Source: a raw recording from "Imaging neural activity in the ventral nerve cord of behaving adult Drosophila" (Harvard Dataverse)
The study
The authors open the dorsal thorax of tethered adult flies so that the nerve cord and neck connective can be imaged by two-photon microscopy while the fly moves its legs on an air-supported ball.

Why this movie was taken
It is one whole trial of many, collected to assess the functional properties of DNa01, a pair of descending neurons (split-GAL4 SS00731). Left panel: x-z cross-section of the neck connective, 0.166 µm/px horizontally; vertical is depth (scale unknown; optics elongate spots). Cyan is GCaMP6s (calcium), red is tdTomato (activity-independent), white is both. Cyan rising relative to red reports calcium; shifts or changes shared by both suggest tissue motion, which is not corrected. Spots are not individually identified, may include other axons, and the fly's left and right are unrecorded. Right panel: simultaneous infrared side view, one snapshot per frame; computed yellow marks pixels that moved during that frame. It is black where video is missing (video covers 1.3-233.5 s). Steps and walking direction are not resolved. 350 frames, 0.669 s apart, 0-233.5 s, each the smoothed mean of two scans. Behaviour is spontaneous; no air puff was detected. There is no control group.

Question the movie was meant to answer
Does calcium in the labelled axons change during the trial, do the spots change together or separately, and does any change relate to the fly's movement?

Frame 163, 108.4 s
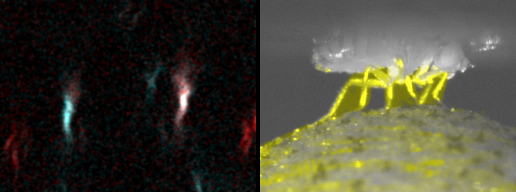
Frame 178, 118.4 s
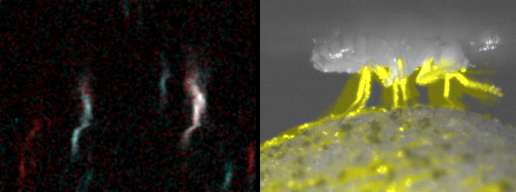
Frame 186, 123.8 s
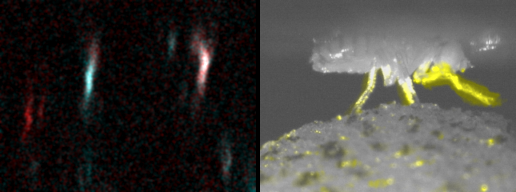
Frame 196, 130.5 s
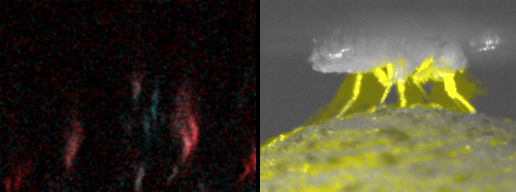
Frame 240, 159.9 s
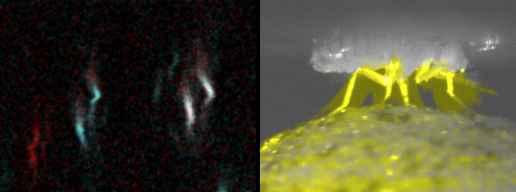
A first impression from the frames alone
The usual side-to-side calcium asymmetry reverses at movement onset, and the normally GCaMP6s-rich axon rebuilds very late. Both clusters lean toward tdTomato at 130.5 s. By 131.1-132.5 s the near-balanced one has doubled its GCaMP6s relative to tdTomato while the usually richer one has not moved. At 133.1 s the near-balanced core is bright while its partner is still dull, and the partner regains GCaMP6s dominance only around 147-151 s, although the legs move throughout. A fixed expression ratio cannot reverse sign, and a lag of more than ten seconds exceeds GCaMP6s kinetics. Two axons of one descending type were therefore probably driven separately at walking onset, perhaps by a long initial turn or a slowly returning command on one side.

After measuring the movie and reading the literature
One steering axon restarts seconds before its partner
When this fly moved again after a rest, calcium in one of two labelled axons rose at once while the other stayed at its resting level for about three seconds, a single example that fits the published finding that the left and right DNa01 steering cells act partly independently.

DNa01 is a pair of descending neurons, one per side, linking the brain to the leg circuits. After about seven seconds of rest the fly moved again at 130.5 s. Both main clusters had sunk to low, fairly similar GCaMP6s/tdTomato ratios, about 0.40 on the left and 0.25 on the right. Within three frames the right one more than doubled while the left stayed at 0.33-0.41, so the usual order was inverted in frames 197-200. Three of three ways of measuring agree. tdTomato was steady although the tissue moved 30 pixels sideways, and eight other frames with large sideways shifts do not show the left cluster at its floor. Frames are smoothed means of two scans with about 0.03% saturated pixels; averaging could blur the timing by about a frame but could not invert a ratio for four frames.

The rest of the observation is overstated. The left cluster began to rise about three seconds after onset and was again above the right by 133.8 s. It then dipped, and reached its walking level at 149.9 s. The right cluster was also still climbing. There is a one-sided start of about three seconds, then a slow, partly shared recovery, so the argument from a lag of over ten seconds fails as written.

Does it repeat? Nine of 31 restarts in four trials of three flies were one-sided. But so were 17-19% of 409 windows within walking, so restarts are not clearly special. Measured as change from before onset, seven were right-led and two left-led, and each fly's strong cases were on one side. This favours a fixed difference in threshold more than my first draft allowed. What speaks against it as the whole account is that in this same movie, at 4.0 s, the left cluster rose while the right stayed near its floor. The left was then not at rest, and by change that event falls just short of the criterion. Separate drive remains the best reading, at about 0.75.

The probable reason is turning. The source paper reports weakly correlated left and right A1 signals (r = 0.53) and one-sided events during turns; recordings in PMC12279373 agree. That the fly turned here is untested: there is no treadmill trace, and my proxy was uninformative.

The finding is thus one ordinary example of a published property. One neighbouring event, seen once, may deserve a check: in the next trial one-sided calcium stayed high for about ten seconds after walking stopped, though the tissue was displaced at the time.

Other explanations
1. Common drive with a fixed higher threshold or lower gain on one side. For: restarts from a floor shared by both clusters are same-sided within each fly among strong cases (fly1 3 of 3 right-led; fly3 1 right-led; fly2 2 of 2 left-led); median change favours R in 23 of 31. Against: in fly1 L climbs while R stays near its floor (main 4.0 s; 1415 53.5 s, R 0.33-0.35 for three frames), and 7 episodes in fly1's two trials have L rising without R. These do not all start from rest. About 0.15.
2. Tissue motion or another axon stretch. For: a 30 px horizontal shift at frames 198-199; log L ratio correlates -0.29 with horizontal shift (vertical in a check's first label, horizontal in the second: L 0.09 vertical, -0.29 horizontal). Against: steady tdTomato, and 8 of 8 other large-shift frames do not put L at its floor. Calcium-poor stretches with identical tdTomato are not fully excluded. About 0.07.
3. Colour offset, ROI, averaging or display: 3 of 3 ROI definitions agree. About 0.02.
4. A slowly returning shared command: fits the second half, since both sides climb to about 150 s, not the first 3 s. Can coexist.
5. One cluster is not DNa01: not tested; the paper's Fig. 5c caption has two A1 ROIs. About 0.05.

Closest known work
PMC6197219 (opened): source paper and nearest result. Same neurons and data set; left-right independence and link to turning already reported in pooled form. Left as new: only the description of one restart, with a lag of about 3 s on one side.
PMC12279373 (opened in parts): whole-cell recordings. Right-left firing differences in DNa02 predict rotation, dual DNa01 recordings were similar, both cells hyperpolarise in an example brief stop, and DNa01 has the more sustained steering effect. Differs: electrophysiology; restarts after rest not analysed in the passages read.
PMC9605690 (opened at DNa01 passages): many descending neurons imaged; cites DNa01 turn encoding, finds ipsilateral enrichment of turn-encoding cells. Not DNa01-specific.
PMC12778575 and PMC6031430 (not opened, openings only): steering gestures; optogenetic descending-neuron screen.

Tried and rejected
Corrected from the first draft: the shift at frames 198-199 is horizontal, not vertical; tissue in the 1415 event was displaced, not steady; the claim that the leading side changes within a fly holds by level, not by change from before onset. Tried: shift regression and large-shift frames; three ROI definitions; comparison of restarts with mid-walk windows, which shows only modest enrichment; streak direction as a turn proxy, discarded as unvalidated. First 1415 traces had missing values from large shifts; repaired with per-frame background. Searches gave no paper on DNa01 restart laterality by title or opening. Normalisation in the main movie uses a floor above the true rest level because rest is rare there, which weakens the pooled index.

